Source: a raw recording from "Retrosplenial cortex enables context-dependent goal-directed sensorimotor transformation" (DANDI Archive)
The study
Thirsty head-fixed mice lick for water within 1 s of a 3 ms single-whisker deflection, rewarded only in one of two background noises (alternating every 20 trials); licking after a 10 ms tone is always rewarded. The study asks how context changes cortical activity from sensation to movement.

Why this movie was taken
One of many sessions, not chosen for content. Awake mouse PB187, left dorsal cortex through the skull, widefield jRGECO1a (brighter = more population calcium; single cells unresolved). No laser events are listed. One dF/F panel, black -2.5% to white +9.4%, relative to each pixel's 25th percentile. Anterior right, lateral up, midline along the bottom; top right corner is outside the brain. 200 frames, 0.15 s apart (15 raw frames averaged), 27.8 µm pixels before 2x enlargement. Brown noise (whisker not rewarded): 2.9 s whisker, lick ~3.6 s, no water; 11.6 s tone, lick ~12.3 s, water; 18.4 s tone, lick ~19.4 s, water; 27.5 s no-stimulus trial, no lick. Other movements are unlisted. Approximate positions (x from left, y from top, %): whisker S1 (36,42), whisker S2 (34,26), auditory (26,18), tongue/jaw S1 (61,41), tongue/jaw M1 (74,52), anterolateral motor (80,66), whisker M1/M2 (70,81), retrosplenial (43,90). Blood volume, motion and bleaching are uncorrected here.

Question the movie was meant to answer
Does brightness change around whisker, tone, lick and no-stimulus times, and where and when?

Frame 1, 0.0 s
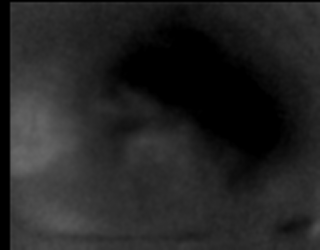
The left dorsal cortex of an awake mouse links sensation to licking. A whisker deflection normally travels through brainstem and thalamus to whisker S1, then to S2 and whisker motor cortex, while a tone reaches auditory cortex. Anterolateral motor and tongue/jaw areas help to plan and drive the lick, and tongue and jaw feedback returns to orofacial S1. jRGECO1a brightens as neurons fire and calcium enters them, so each area reports pooled activity, including neuropil. The session tests how background noise changes this routing. Here brown noise makes the whisker unrewarded, while the tone still pays.

No listed stimulus has occurred, yet the cortex is not uniform. Posterior cortex, probably visual, is about 2% above its baseline, and posterior retrosplenial cortex is slightly raised. A band from lateral somatosensory cortex through tongue/jaw S1 and M1 lies at or below the display floor, reaching the edge of anterolateral motor cortex. Whisker S1 and auditory cortex are about 1% below baseline, like much of the field, with no focal response. The orofacial network may be quiet between licks, but blood absorbing light after earlier, unlisted movement could also darken it. One frame cannot separate these, and the dark band could hide further decreases.

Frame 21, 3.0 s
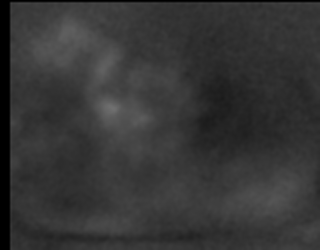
Whisker S1 and S2 now probably carry the deflection delivered about 0.1 s earlier. Compact foci appear together at both expected sites, each rising nearly 3% in one frame, the largest rises in the field, with a broader rise around and posterior to auditory cortex. In other work whisker input reaches S2 only a few milliseconds after S1 (PMC6972923), so frames this far apart cannot order them. The auditory-side rise could be spread from S2, a sound made by the stimulator, or ongoing activity.

Attribution still needs some care. Weaker foci came and went near the S1 site at 0.6–0.8 and 2.6 s, and patches flickered across lateral somatosensory cortex from 0.5 s. None sat at the S1 site just before the deflection, however, and none was paired with S2. Medial frontal cortex, anterior to whisker M1/M2, is slightly raised, but nearby motor cortex was also raised at 2.0 s, before the stimulus.

The dark lateral band did not simply recover. Lateral somatosensory cortex rose at 0.5 s and was back at the floor by 0.9 s, and tongue/jaw S1 rose from 0.6 s, then fell to about -2% by 2.6 s. Tongue/jaw M1 remains low, with no lick yet. Such fast reversals favour bursts and pauses in firing over blood volume.

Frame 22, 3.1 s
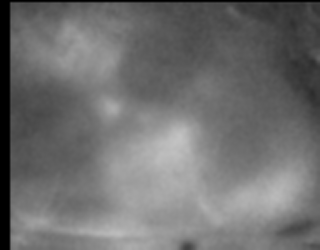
Much of dorsal cortex is now active, about 0.25 s after the deflection and before the lick detected near 3.6 s. The strongest new rise lies between whisker S1 and the midline, medial and posterior to tongue/jaw S1, where limb and trunk sensorimotor cortex probably sits. Medial frontal cortex, already slightly raised, also brightens strongly. Together they suggest the mouse has begun a body or whisking movement, with motor commands and sensory feedback recruiting these areas, perhaps alongside lick preparation.

Whisker S1 keeps its compact focus, but it brightens little more than its surroundings, so the spread is not simply growth of that spot. The broad auditory-side rise strengthens and now engulfs the S2 streak. Tongue/jaw S1 and M1 leave their low state yet lag behind their neighbours.

Sharp contrast along the midline and vessels points to brain motion, which may inflate the field-wide rise; the broad regional peaks are more likely neural.

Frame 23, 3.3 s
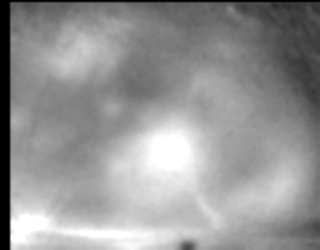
The cortex has moved from a small sensory response to widespread activity that probably accompanies movement, about 0.4 s after the deflection and still 0.3 s before the detected lick. The limb and trunk sensorimotor region keeps intensifying, its anterolateral part now exceeding the +9.4% display ceiling, which hides its true peak. This compact growth strengthens the idea of a limb or postural movement, with motor drive and proprioceptive feedback pooling there, though no movement record confirms it. Posterior, probably visual, cortex joins, rising about 3%, perhaps through arousal or movement.

Whisker S1 does not follow: its focus holds roughly the same brightness while neighbouring cortex rises around it, so its local response has stopped growing. Posterior retrosplenial cortex surges to the ceiling together with the adjoining midline. Calcium-insensitive tdTomato shows positive midline signals during similar tasks (PMC8285666), so brain motion or vessels probably drive much of this surge.

Medial frontal cortex and the auditory-side region gain more modestly. Tongue/jaw S1 and M1, already above baseline, reach about 5% without a dominant focus, compatible with lick preparation but not specific to it.

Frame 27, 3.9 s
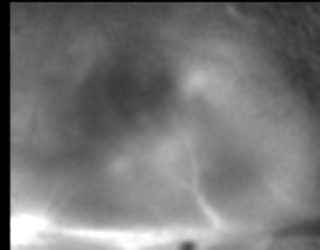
The limb and trunk sensorimotor burst ends around the lick, while orofacial cortex stays engaged. The burst spreads to its widest above-ceiling extent at 3.5 s, just before the detected lick, has shrunk by 3.6 s, and is only modestly raised by 3.9 s. So brief a surge fits a movement accompanying lick initiation, with calcium clearing once firing drops.

Tongue/jaw S1 behaves differently: a compact focus near its lateral edge sharpens after the lick and persists as surrounding cortex fades. It probably carries touch and jaw feedback from the tongue, though it grew from an earlier diffuse rise. Tongue/jaw M1 stays moderately raised, and medial frontal cortex declines.

Whisker S1 loses its focus by about 3.6 s and settles near baseline, and the auditory-side rise fades too. Inhibition or the end of drive could explain this, as could growing blood absorption. Posterior retrosplenial cortex stays at the ceiling alongside persistently bright midline and vessels, which strengthens the case for a motion or vascular contribution there.

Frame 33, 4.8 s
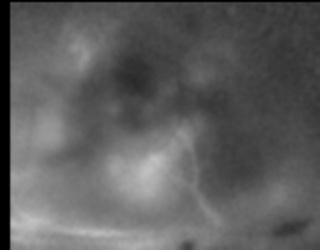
The bout around the unrewarded lick winds down, and activity passes from orofacial cortex to other areas. Tongue/jaw S1 keeps its compact focus, which peaks near 4.2 s, about 0.6 s after the detected lick, then nearly vanishes by 4.8 s. That fits continuing tongue or jaw movement that then stops. Tongue/jaw M1 and anterolateral motor cortex fade alongside it.

Limb and trunk sensorimotor cortex reactivates from about 4.3 s, peaks near 4.7 s and is weaker by 4.8 s, centred posterior and medial to the earlier burst. This is probably a second, different body movement. Auditory cortex flares focally at 4.5–4.7 s without a listed tone, perhaps from self-made sound or ongoing activity. A posterior, probably visual, patch follows at 4.8 s. Whisker S1 stays near baseline.

Posterior retrosplenial cortex, midline and vessel dim together after 4.3 s, so the earlier retrosplenial surge was probably largely motion or vascular rather than neural.

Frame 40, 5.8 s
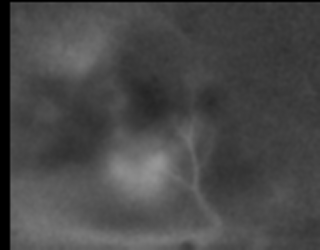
The mouse's cortex is settling after the lick bout, but limb and trunk sensorimotor cortex keeps firing in waves. This region dips at 5.0 s, rebounds at 5.1–5.4 s, then declines into two adjoining foci that outlast the surrounding activity. The weakening noted at 4.8 s was therefore not the end of this episode. Repeated limb or postural adjustments, with proprioceptive feedback, could drive it, though no movement record confirms that.

The posterior, probably visual, patch fades almost completely, and medial frontal cortex declines; tongue/jaw areas stay low, arguing against renewed licking. Auditory cortex fluctuates without a listed tone, ending weaker but broader. A small focus near whisker S1 appears weakly from 5.0 to 5.7 s without a new deflection, perhaps from self-generated whisking or ongoing activity.

Much of cortex dims, probably from falling calcium plus delayed blood absorption. The sharp midline contrast softens by 5.4 s, supporting the earlier reading that brain motion contributed there.

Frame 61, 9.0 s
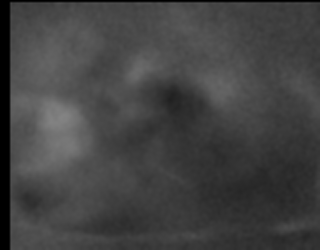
The cortex had not settled, as I suggested at 5.8 s: limb and trunk sensorimotor cortex fires three more waves before falling silent. It is strong at 6.1–6.5 s, again at 6.9–7.2 s, drops to about 2% by 7.7 s, flares at 7.8–8.0 s, then fades to near baseline by 9.0 s. Two adjoining foci recur; they are almost equal in the first wave and the anterior one leads at 6.9–7.2 s, so different body-part representations may be recruited in turn by repeated unlisted movements. The branching vessel's contrast is weak at 8.0 s while this region is bright, favouring neural activity over motion or blood there.

Auditory cortex follows the same rhythm without a listed tone: it peaks near 6.4 s, falls close to baseline by 7.7 s and rebounds with the limb flare at 8.0 s. Sound made by the moving mouse, or movement and arousal signals reaching auditory cortex, could couple them.

As the limb signal ends, a posterior, probably visual, area is mildly raised from 8.1 s and dominates at 9.0 s. Small foci also appear lateral and anterior to whisker S1 and near tongue/jaw S1 from 8.4 s, encircling a dim site between them at 8.7 s. This could be ongoing activity or a change in behavioural state; no lick is listed.

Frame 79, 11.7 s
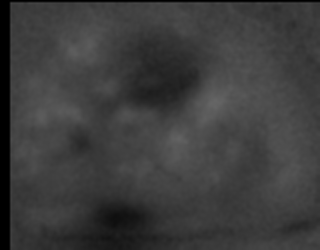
Auditory cortex is probably starting to carry the rewarded tone, delivered about 0.1 s before this frame. A modest, compact rise of just over 1% appears at its expected site, which had no focus in the three preceding frames, while somatosensory cortex falls. Thalamic input would arrive this early, though one frame cannot exclude ongoing activity. Anterolateral motor cortex shows no strong lick-related rise yet.

Before the tone, ongoing activity shifted between areas. The posterior, probably visual, area stayed active through 10.4 s, extending toward auditory cortex at 9.9 s, then collapsed by 10.8 s. Cortex anterior to whisker S1 was active at 10.2–10.4 s; activity then peaked at 10.8 s between whisker and tongue/jaw S1, alongside frontal motor cortex. At 11.0 s lateral somatosensory cortex dropped to the display floor.

It woke again at 11.4 s, 0.2 s before the tone: tongue/jaw S1 formed a strong focus and lateral somatosensory cortex brightened beside it. By this frame the lateral patch has gone dark and the orofacial focus is fading. So fast a drop favours a pause in firing over blood absorption. Spontaneous sensorimotor coupling or small face movements could drive these bursts, and the orofacial focus cannot be a response to the tone. Retrosplenial cortex has been low since 11.1 s.

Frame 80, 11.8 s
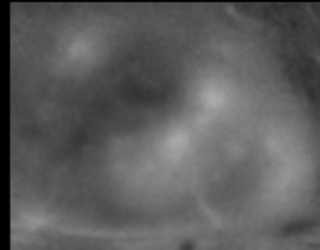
The tone response is now more convincing, and activity is spreading into sensorimotor and frontal cortex about 0.25 s after the tone and before the lick detected near 12.3 s. Auditory cortex strengthens around the focus already faint at 11.7 s, as expected if thalamic input and local recurrent excitation are building. Whisker S1 stays low without a focus, so the sensory rise is regionally selective.

Two foci, also faintly present before, intensify in place: one near tongue/jaw S1, the other posterior and medial to it, probably in limb cortex. A broad limb and trunk rise adjoins the latter, and a frontal arc brightens in and anterior to anterolateral motor cortex. Tongue/jaw M1 gains less. This fits lick preparation combined with early face or body movement.

Retrosplenial cortex loses its dark patch within 0.15 s, making blood absorption an unlikely main cause; the suddenly bright midline and frontal vessel suggest that brain motion contributes.

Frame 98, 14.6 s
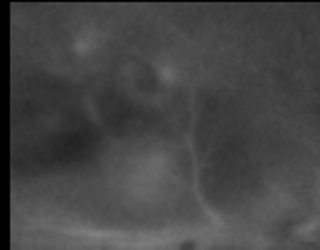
Rewarded licking probably drives a longer orofacial response than the unrewarded lick did. Auditory cortex peaks at 12.0 s, about 0.4 s after the tone, and still shows two adjoining patches at the lick near 12.3 s, when a continuous band joins the lateral part of tongue/jaw S1 to anterolateral motor cortex. The motor end loses about a third of its signal by 12.8 s while the orofacial S1 focus barely falls. Both then brighten again, peaking together at 13.4 s, about 1.1 s after the lick, and collapse together by 14.0 s. A second burst of licking or swallowing would explain this joint rebound better than a motor command giving way to feedback. The focus after the first lick vanished within about 1.2 s, so drinking may explain the difference, but this is one trial of each.

Auditory cortex loses most of its focus by 13.2 s, then flares at 14.1 s without a listed tone. Limb and trunk cortex rises from 13.5 s as orofacial activity falls and peaks with that flare, as after the first lick; a postural adjustment is likely. Whisker S1 shows no clear response.

By 14.6 s most activity has waned. The midline and vessel, brightest around licking, suggest motion; delayed blood absorption may deepen the dimming.

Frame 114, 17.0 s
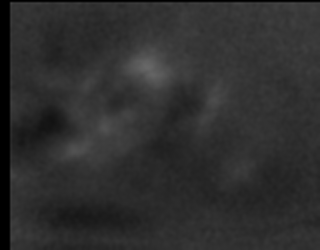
The cortex probably shifts from movement-related activity toward quieter, spontaneous fluctuations before the next tone. Limb and trunk sensorimotor cortex fades to near baseline by 16.2 s, and the midline and vessel contrast largely disappears by 16.5 s, as expected if the animal and brain were becoming still.

Local populations then switch on and off without a listed stimulus. The posterior, probably visual, area brightens by 15.0 s and broadens by 15.8 s, then plunges to near the display floor between 16.2 and 16.5 s. So fast and compact a drop favours a pause in firing over blood absorption. Lateral somatosensory cortex, anterolateral to whisker S1, flares at 15.8 s, goes dark at 16.2 s and is active again by 17.0 s; slow alternation like this is known from quiet wakefulness.

Tongue/jaw S1 shows a brief focus at 16.4–16.5 s, and by 16.7 s its lateral part has dropped toward the floor, so it probably joins this alternation; small mouth movements are also possible, though no lick is listed. Auditory cortex falls silent, leaving a low background before the 18.4 s tone.

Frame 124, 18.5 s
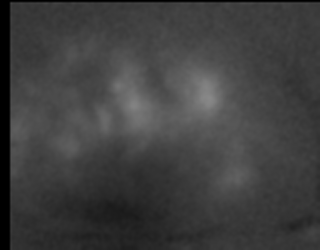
Somatosensory and frontal motor cortex pause and reactivate together before the tone, a rhythm known from quiet wakefulness. By 17.2 s, lateral somatosensory cortex anterior to whisker S1 falls from raised activity to the display floor, while a motor area between tongue/jaw M1 and whisker M1/M2 also dims. Somatosensory activity is partly back by 17.4 s and peaks at 17.6 s, and both areas are bright at 17.7 s, too quick a reversal for blood volume. Linked S1–M1 circuits probably share these pauses and bursts, as the 10.8 s pairing hinted; small whisker or face movements could also contribute.

Auditory cortex shows only faint, diffuse streaks at 18.5 s, about 0.1 s after the tone, so no clear response is established. Tongue/jaw S1 and cortex at and just anterior to whisker S1 are stronger. Both had nearly emptied by 18.2–18.3 s, tongue/jaw S1 after a brief flicker, and both rise by 2–3% in this frame. The tone may therefore have helped to trigger them, perhaps through a startle-like face movement, but the first tone produced no such jump, so spontaneous reactivation is at least as likely. A mild field-wide rise may mark early arousal or movement; retrosplenial cortex stays low.

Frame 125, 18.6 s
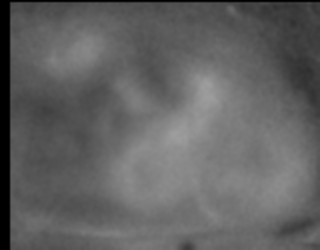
Auditory cortex now probably responds to the tone, about 0.25 s after it sounded: an elongated focus grows where only faint streaks lay at 18.5 s. Thalamic input amplified by local recurrent excitation could drive it. The same site rose at this delay after the previous tone, but also, and more strongly, after the whisker deflection. Part of the rise may therefore be non-auditory; tones trigger small whisker and body twitches in other mice, and twitches themselves engage some auditory neurons (PMC13326863).

Limb and trunk cortex simultaneously rises from below baseline into a broad active field, while an arc through anterolateral and medial frontal motor cortex brightens. Tongue/jaw S1 brightens only slightly from its pre-existing focus. Similar spread began about 0.25 s after the whisker deflection and first tone, yet this lick comes later, still about 0.8 s away. The spread therefore seems tied more to the stimulus, perhaps through arousal or early body movement, than to the lick itself.

Activity at and anterior to whisker S1 stays level while the field rises around it, so its burst has stopped growing. Retrosplenial cortex again loses its dark patch as the midline brightens, so brain motion probably contributes there.

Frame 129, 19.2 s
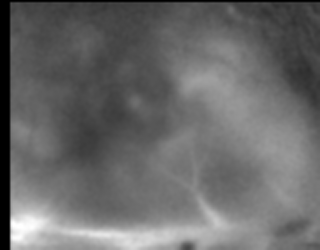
Sensory and limb activity subsides while the orofacial network stays engaged, probably preparing the lick detected near 19.4 s. Auditory cortex peaks at 18.8 s, about 0.4 s after the tone, and has lost over half its signal by 19.2 s, leaving little focus, as expected for a brief sensory response. Limb and trunk cortex also peaks at 18.8 s, then halves before the lick. This supports a link to the stimulus or an early body movement, and weakens my 3.9 s suggestion that such a burst accompanies lick initiation.

A band persists from lateral tongue/jaw S1 to around anterolateral motor cortex, while frontal cortex between tongue/jaw M1 and whisker M1/M2 dims. Planning or undetected jaw movement could sustain the band before tongue contact.

Whisker S1 and nearby cortex dim, leaving a small focus at 19.2 s; reduced firing or blood absorption could explain this. Posterior, probably visual, cortex moves the other way, staying near 3% at 18.8–19.2 s, perhaps through arousal. Posterior retrosplenial cortex nears the ceiling as the midline and vessel sharpen, so brain motion probably contributes there, even before the lick.

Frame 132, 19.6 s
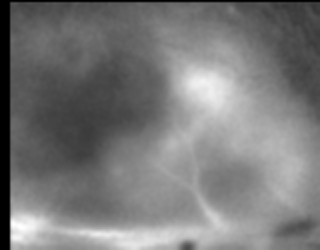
Tongue/jaw S1 now switches from sustained moderate activity to a strong response that probably carries tongue, jaw and water feedback. The orofacial band barely changes up to 19.4 s, about when the lick is detected, then a compact focus at the lateral part of tongue/jaw S1 surges by 19.5 s and nears the display ceiling by 19.6 s. This step after the lick separates probable feedback from the earlier preparatory activity more clearly than the first lick did. The midline and vessel change little, so motion is unlikely to explain the focus.

Anterolateral motor cortex also strengthens, consistent with continued licking, and limb cortex medial and posterior to the focus rises modestly. Auditory cortex and the area posterior to it flare at 19.5 s and are weaker by 19.6 s, perhaps reflecting valve or licking sounds. Whisker S1 loses its small focus within a broadening dark region, through reduced firing, inhibition or blood absorption.

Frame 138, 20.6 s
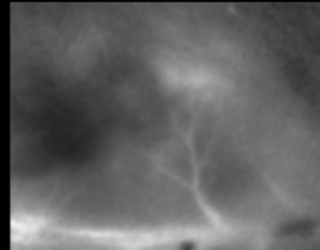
Tongue/jaw S1 moves from a strong initial response after the lick to a weaker, sustained one, probably as continued licking or drinking keeps feedback flowing. Its focus falls steeply from 19.6 to about 20.1 s, then persists, with its posterior-lateral part rebounding slightly at 20.4 s. Different tongue, jaw or lip inputs could shift the active population this way; adaptation may contribute to the early fall. Anterolateral motor cortex declines alongside it, each losing roughly a third of its signal by 20.1 s, so motor drive and orofacial feedback seem to wane together rather than in sequence. Orofacial S1 remains active 1.2 s after this lick, whereas it had nearly emptied by then after the unrewarded one, though trials are few.

A small focus beside whisker S1 peaks at 20.0 s and is fading by 20.1 s without a deflection, perhaps from whisking or face contact. Limb cortex wanes by 20.6 s, auditory cortex rises weakly, and posterior, probably visual, cortex darkens further through reduced firing or delayed blood absorption. Vessel branches sharpen as neighbouring cortex dims, so motion or vascular change still contributes.

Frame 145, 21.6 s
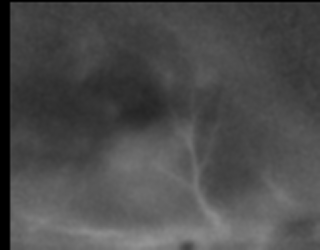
Limb and trunk sensorimotor cortex fires a short burst as the orofacial response ends, so a postural or limb movement probably follows the bout of licking. This region surges within 0.15 s at 20.7 s, stays strong at 20.9 s, and decays to a weak patch by 21.6 s. The midline and vessel barely change at its onset, which favours neural activity. Auditory cortex grows a compact focus alongside it, peaking near 20.9 s without a listed tone.

Limb and auditory activity also rose together as orofacial activity fell after the previous two licks, rewarded and unrewarded. The pairing therefore does not require water; sound made by the moving mouse could be its auditory part.

Tongue/jaw S1 fades steadily to a trace, suggesting licking or drinking stops. Posterior retrosplenial cortex and the midline dim together after 21.0 s, again pointing to motion or blood there. The darkest area is now just anterior to whisker S1, through reduced firing or delayed blood absorption.

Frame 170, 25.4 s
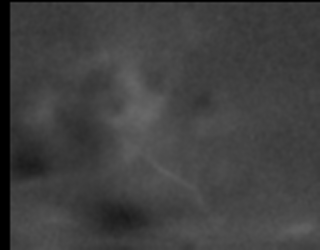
Limb and trunk sensorimotor cortex fires repeated waves, then falls silent, so the burst near 20.7 s was the start of a longer episode rather than the isolated event I described. It rebounds at 22.2 s, dips at 22.7 s, is active again from 23.0 s, strongest at 23.6–24.3 s, and fades after 24.6 s to about 1% by 25.4 s. A compact posterior-lateral focus stands out within it from 23.0 s, as if one body-part representation were recruited more. The waves resemble those after the first lick, fitting repeated, unlisted postural or limb movements. Vessel and midline contrast weakens while this region strengthens, favouring neural activity.

Auditory-side foci also come and go without a listed tone, but follow the limb waves only loosely here. Whisker S1 carries a small focus at 23.0–23.7 s without a deflection, perhaps from whisking. By 25.4 s, cortex just anterior to whisker S1, darkest at 21.6 s, is modestly raised, while compact retrosplenial and posterior, probably visual, areas go dark within about 0.6 s. Such local drops suggest pauses in firing more than blood absorption. With the midline faded, the mouse has probably returned to quiet, spontaneous fluctuations.

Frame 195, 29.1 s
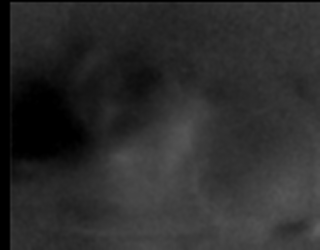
The cortex stays in quiet, spontaneous fluctuation through the no-stimulus trial at 27.5 s, with no clear auditory focus or the broad limb and frontal spread that followed the whisker and tones. This single trial supports tying that spread to stimuli rather than trial timing.

Lateral somatosensory cortex and tongue/jaw S1 form small foci from 26.6 s, and the orofacial one strengthens by 27.3 s, before the trial, then vanishes by 27.9 s. Whisker S1 and cortex just anterior then flare without a deflection, shift posterior-laterally by 28.5 s and go dark by 29.1 s. Spontaneous bursts or self-generated whisking could do this. These flares match the first frame of the 3.0 s whisker response, but stay below half of the roughly 5% it reached at 3.1 s and lack an equal S2 focus, which favours a real response to the deflection.

Posterior, probably visual, cortex swings hardest: at the floor at 25.6 s, recovered and raised by 26.8 s, at the floor again from 27.9 s, bright with retrosplenial cortex at 28.5 s, then at the floor from 28.8 s. Such reversals favour synchronized bursts and pauses in firing over blood volume. Limb cortex is only modestly raised at the end.

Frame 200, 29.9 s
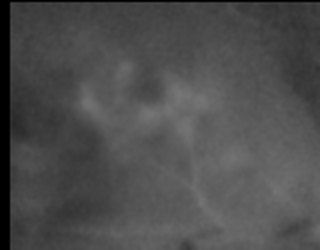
Somatosensory cortex wakes from its pause in a burst that ends in a ring. Small foci form around whisker S1 and its anterolateral neighbour by 29.3 s, merge by 29.4 s and peak at 29.6 s. By 29.7 s the centre has lost about two thirds of its signal while the rim has fallen much less, leaving a ring that breaks into foci by 29.9 s. The ring covers nearly the same cortex as the patch before it, and only its anterior and medial rim gains, so the first populations probably fall silent sooner rather than a wave spreading evenly outward. Recovery after the burst or local inhibition could do this; with no deflection listed, self-generated whisking could also drive the burst. A dim site anterior and lateral to whisker S1, visible inside the patch at 29.6 s, was also encircled at 8.7, 16.4 and 25.2 s, so local anatomy may shape the ring. Posterior, probably visual, cortex leaves the display floor by about 29.6 s, again too fast for blood volume alone.

In the last 0.15 s frontal motor, orofacial and anterior cortex rise diffusely, limb cortex less, while the midline and vessel sharpen. The mouse probably starts to move or becomes aroused, with brain motion adding to the signal. Because no stimulus is listed, this weakens my 29.1 s inference: broad activation may follow arousal or movement, which stimuli often, but not exclusively, trigger.

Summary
Sensory cortex receives stimuli, frontal and orofacial areas help to plan and drive licking, and movement returns feedback to somatosensory cortex. jRGECO1a reports pooled calcium across these areas.

After the whisker deflection at 2.9 s, whisker S1 and S2 formed paired foci at 3.0 s. Limb, trunk and medial frontal cortex rose broadly from 3.1 s, before the unrewarded lick near 3.6 s. Tongue/jaw S1 then formed a focus that peaked near 4.2 s and had nearly vanished by 4.8 s.

After both tones, auditory, limb and frontal activity grew within about 0.25 s (11.8, 18.6 s). Around and after the rewarded licks, tongue/jaw S1 responded strongly (peaks at 13.4 and 19.6 s) and stayed active for over 1.2 s, with motor activity broadly following it down.

Limb and trunk cortex fired after each lick bout, often in waves (4.3–8.4, 13.5–14.4, 20.7–24.8 s), probably with unlisted movements. Between events, visual, somatosensory and tongue/jaw areas alternated between activity and silence, including a somatosensory burst that became a ring at 29.3–29.9 s.

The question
Yes, in part: brightness changes around events, but ongoing activity changes too. The paired whisker S1 and S2 rise at 3.0 s was the largest such pairing in this movie; S1 reached about 5% at 3.1 s, while spontaneous foci stayed near 2%. Three deflections in another session of this mouse each raised both sites by about 2.5–3.3%. Auditory cortex rose about 0.25 s after both tones, but more strongly after the deflection, so it is not specific to tones. Tongue/jaw S1 surged most clearly after the last lick (19.5–19.6 s), when midline and vessel changed little. Broad spread followed each stimulus but not the no-stimulus trial at 27.5 s; a diffuse rise at 29.9 s without a stimulus shows it is not exclusive. A calcium-insensitive tdTomato mouse showed a posterior midline surge around a lick but only small, slower changes laterally, so retrosplenial and midline brightness here is unreliable. Only brown noise was sampled, so context cannot be tested. Few trials, unlisted movement and uncorrected blood and motion limit attribution.

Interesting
1. Limb cortex and auditory cortex became active together after lick bouts without a listed tone (4.5–4.7, 14.1, 20.7–20.9 s), and fluctuated together after the first two bouts but only loosely after the third. Body movement may make sound or send movement signals to auditory cortex; whole-body twitches engage auditory neurons in other mice (PMC13326863). Moderately confident in the pairing, less in its cause. Test with body video, a microphone and sound masking.

2. Activity around whisker S1 became a ring with a dim centre at 29.7–29.9 s, mainly because the centre fell faster than the rim. A dim site just anterior and lateral to whisker S1 was also encircled at 8.7, 16.4 and 25.2 s. Recently active neurons may fall silent first, or a local representation with its own timing may sit there. Low to moderate confidence. Test with the unaveraged frames, blood correction, whisker video and mapping of whisker, nose and lip sites.

3. Tongue/jaw S1 stayed active longer after both rewarded licks (about 1.6–1.8 s) than after the unrewarded one (about 1.2 s). Anterolateral motor cortex dipped early after the first rewarded lick but then rebounded and fell with it, and declined in parallel after the second, so continued licking for water may sustain both. Low to moderate confidence with three licks. Test by omitting water on some trials, matching lick counts, and numbing the tongue.

